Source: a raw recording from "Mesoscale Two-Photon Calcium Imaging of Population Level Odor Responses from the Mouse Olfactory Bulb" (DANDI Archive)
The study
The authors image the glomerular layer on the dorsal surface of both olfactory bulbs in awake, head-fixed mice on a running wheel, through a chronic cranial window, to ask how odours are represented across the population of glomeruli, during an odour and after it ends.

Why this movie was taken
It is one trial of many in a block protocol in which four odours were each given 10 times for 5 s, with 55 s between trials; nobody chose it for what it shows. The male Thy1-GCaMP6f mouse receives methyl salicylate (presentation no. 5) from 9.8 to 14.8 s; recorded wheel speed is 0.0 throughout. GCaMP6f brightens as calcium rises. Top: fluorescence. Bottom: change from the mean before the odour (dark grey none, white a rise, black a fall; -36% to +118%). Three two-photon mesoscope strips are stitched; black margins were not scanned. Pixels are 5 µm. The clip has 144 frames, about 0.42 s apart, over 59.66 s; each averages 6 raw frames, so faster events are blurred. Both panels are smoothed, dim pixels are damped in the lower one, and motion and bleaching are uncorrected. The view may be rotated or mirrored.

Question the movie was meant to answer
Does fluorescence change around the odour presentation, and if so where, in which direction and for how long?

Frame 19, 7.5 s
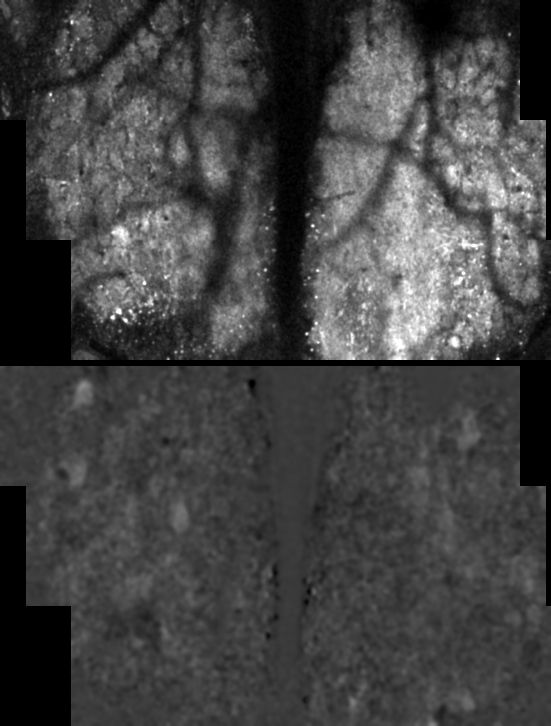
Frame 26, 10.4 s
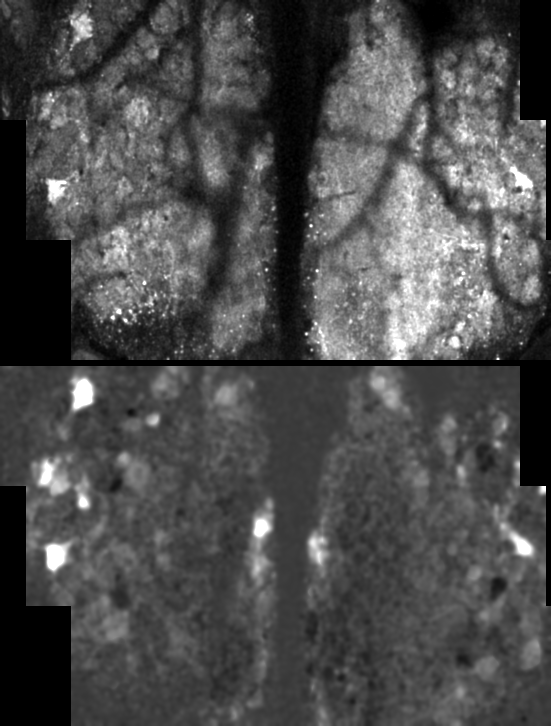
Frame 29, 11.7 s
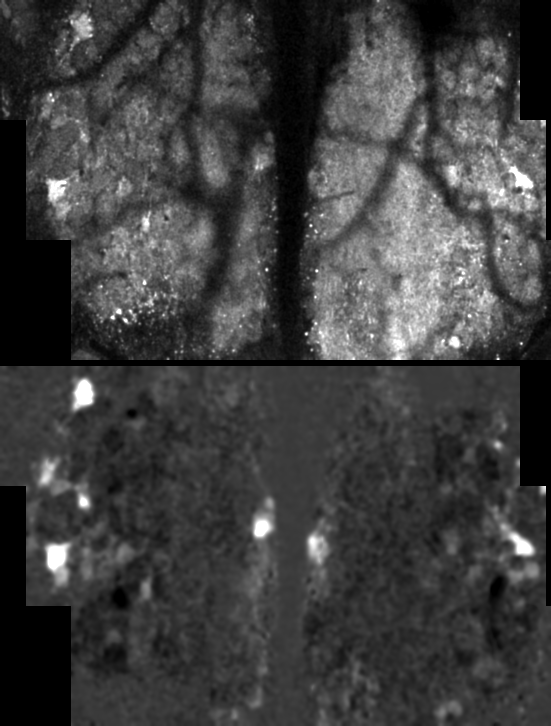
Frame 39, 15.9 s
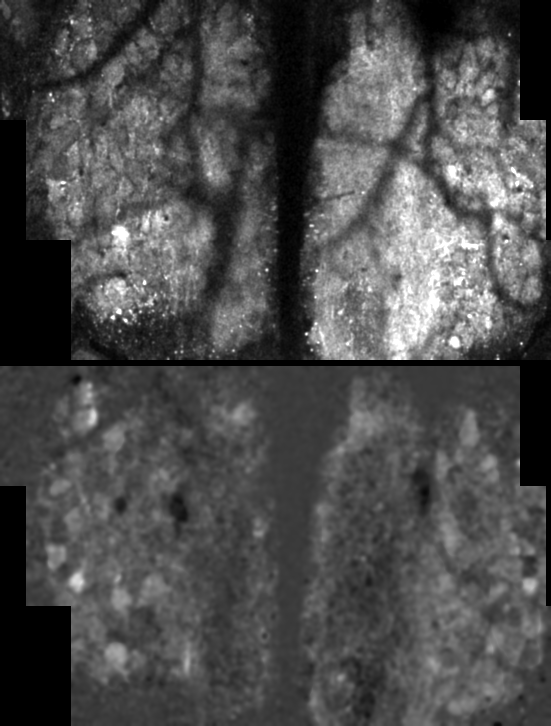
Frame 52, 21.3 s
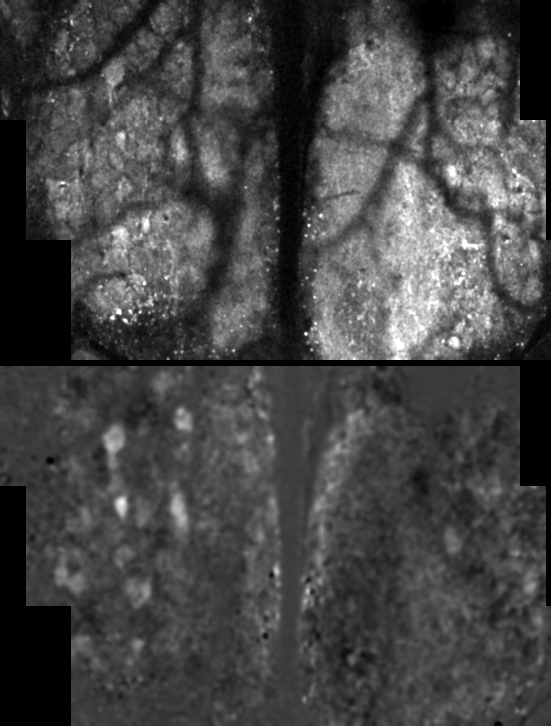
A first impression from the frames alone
Suppression is already deep before the strongest excitation appears. Seen: in the first odour view (10.0 s, nominal onset 9.8 s) the clearest suppressed glomerulus is already very low, while the far-lateral glomerulus that becomes the strongest responder has not visibly risen and others have only begun. One view later those responders are at white. Inference: if lateral inhibition driven by the strong responders were the cause, suppression should not lead them. The order fits faster inhibition from the early responders, a direct loss of receptor drive, or a drop that began before odour reached the nose. The summary says the matching glomeruli in a second trial were already low when the odour began, so on a regular 60 s schedule an anticipatory or valve-airflow effect deserves testing.

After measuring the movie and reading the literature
Whether odour suppression comes first stays unresolved
In one trial, one mirrored pair of glomeruli (odour-input units of the brain) went dark almost fully in the first 0.4 s view after an odour valve opened, but 11 of 37 other spots had already brightened in that same view, so the movie cannot show which came first.

Which came first, darkening or brightening, cannot be decided from this movie. The tests that would decide it are raw frames before averaging, a breathing record, blank-air trials and repeats; none is available here.

Glomeruli are the units where receptor neurons pass odour signals to the olfactory bulb's output cells. Many are active before any odour, so an odour can darken them. The first reader saw the clearest darkened glomerulus already low while the strongest bright one had scarcely risen. That comparison is real. In the first view wholly after the valve, the dark glomerulus and its mirror partner lay 29 and 27 points below their surroundings, lower than in any of 107 non-odour bins, while the strongest lateral responder stood at 8% of its final rise. Movement was negligible. The two partners share noise, so they count as one event.

Yet the slow lateral responder is one comparison among many. In the same view 11 of 37 excited spots were above noise, against 3 of 22 suppressed spots, and the medial pair had gained 140% and 118%. Early responders are therefore available as a source of inhibition, although nothing here shows that they act so.

One measurement goes against this caution. A simple step model puts the dark pair's loss about 0.1 s before the valve (range -0.37 to 0.23 s) and the earliest fitted rises near 0.23-0.27 s, so it favours the pair leading (P 0.95-1.00 against six glomeruli). But a loss centred before the valve is too early for an inhaled odour. A spontaneous or breathing-linked downswing running into a real odour suppression would give the same picture; this is inference. The right partner was already 13 points low, about two standard deviations, in the bin straddling the valve.

Expectation over several seconds is unlikely: no ramp was seen, and in the same mouse's other methyl salicylate session dark spots were as common before the odour as elsewhere. A drop in the last 0.2 s before the valve is not excluded.

The early suppression appeared in 0 of 5 other movies. Their smaller falls are harder to detect, so this is failure to repeat rather than proof of the opposite. An allyl sulfide trial contains a bilateral dip straddling the valve that turns into excitation, a warning that unrelated dips can coincide with onset.

The source paper reports suppression during odours, but the passages read give no onset order. The nearest paper aligned responses to inhalation and found inhibitory initial responses and a window of about 30 ms, ten times finer than these bins. What remains new is only a suggestion from one pair in one trial.

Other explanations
1. True fast lead of suppression by loss of receptor drive, in this pair. About 15%. For: a check fit; reduced glutamate accompanies most suppression in PMC8059884. Against: 1 pair, 1 trial, 0 of 5 movies; fit assumes one step.
2. Inhibition by early responders (medial, right-lateral), which are bright in the same bin. Compatible with the 30 ms window of PMC12236928, but the one-step fit does not favour it. About 15% as a separate cause; 1 and 2 cannot be separated here.
3. Expectation on the fixed schedule: about 5%. No multi-second decline. In rec_16120030 pre-onset dark spots, 13-19, match the non-odour mean of 13.3, and its low state also occurs between bursts before and after odour. A drop within the 0.2 s before the valve is NOT excluded (right -13 in bin 23).
4. Breathing pause or valve airflow alone: about 3%, though likely as a contributor (see best explanation). rec_16120026 has a bilateral dip of about -25 in the bin straddling its valve, before broad excitation. No breathing record.
5. Artefact or chance: about 2%. Shift <=0.15 px; 0 of 107, though dark-blob count at onset, 4, is below the non-odour maximum of 5.
PROCESSING: six-frame averaging mixes pre- and post-valve time and creates the apparent simultaneity or order. Change-panel clipping at +118% hides strong rises. Fluorescence also clips: 87 and 108 of 149 pixels in x57,y195 and x523,y184, 46 in the left suppressed spot; without clipped pixels that spot is still 1.07 of plateau. A baseline mean that includes bursts makes quiet periods look suppressed.

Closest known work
Nearest: PMC12236928 (opened by passages): Thy1-GCaMP6f glomeruli and mitral/tufted cells aligned to first inhalation; cells of late glomeruli have inhibitory initial responses, excitability falls after about 30 ms. Same: early inhibition. Differs: sniff aligned, cells, optogenetics. Left as new here: nothing established, only a suggestion in one glomerular pair.
PMC8059884 (opened by passages): mitral/tufted suppression nearly always accompanied by reduced glutamate. Differs: the passages read do not compare onset order across glomeruli.
PMC11908152 (opened by passages): awake mitral/tufted glomeruli, suppression grows with excitation; amplitude, not latency.
PMC3610170 (opened by passages): awake glomerular dynamics predicted from sniffing and global fluctuation; supports the breathing contribution.
PMC13116878 (opened by passages): glomerulus-specific basal activity permits graded decreases; not onset timing.
Economo et al. 2016: seen only as a reference, not opened.

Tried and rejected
My first draft said the order claim simply failed; the one-step fit speaks for a lead in this pair, so this is now 'cannot tell'. An earlier fit on the first bin alone, treating the mirror partners as independent, gave P=0.96 against the right medial glomerulus but ran to the edge of its range and was replaced. My first draft also misread the right glomerulus before onset: it is +4 then -13, not +6 then -5, and called suppression 'clearly later' in three movies, which smaller amplitudes do not support. Its 73% for x523,y184 was inflated by clipped pixels. Raw change-panel values swing 10-20% bulb-wide, so surround correction was needed. Dark-blob count was not distinctive (4 v maximum 5). The allyl sulfide dip was rejected as a replicate: it straddles the valve, involves many glomeruli and becomes excitation. Its running bout is another confound.

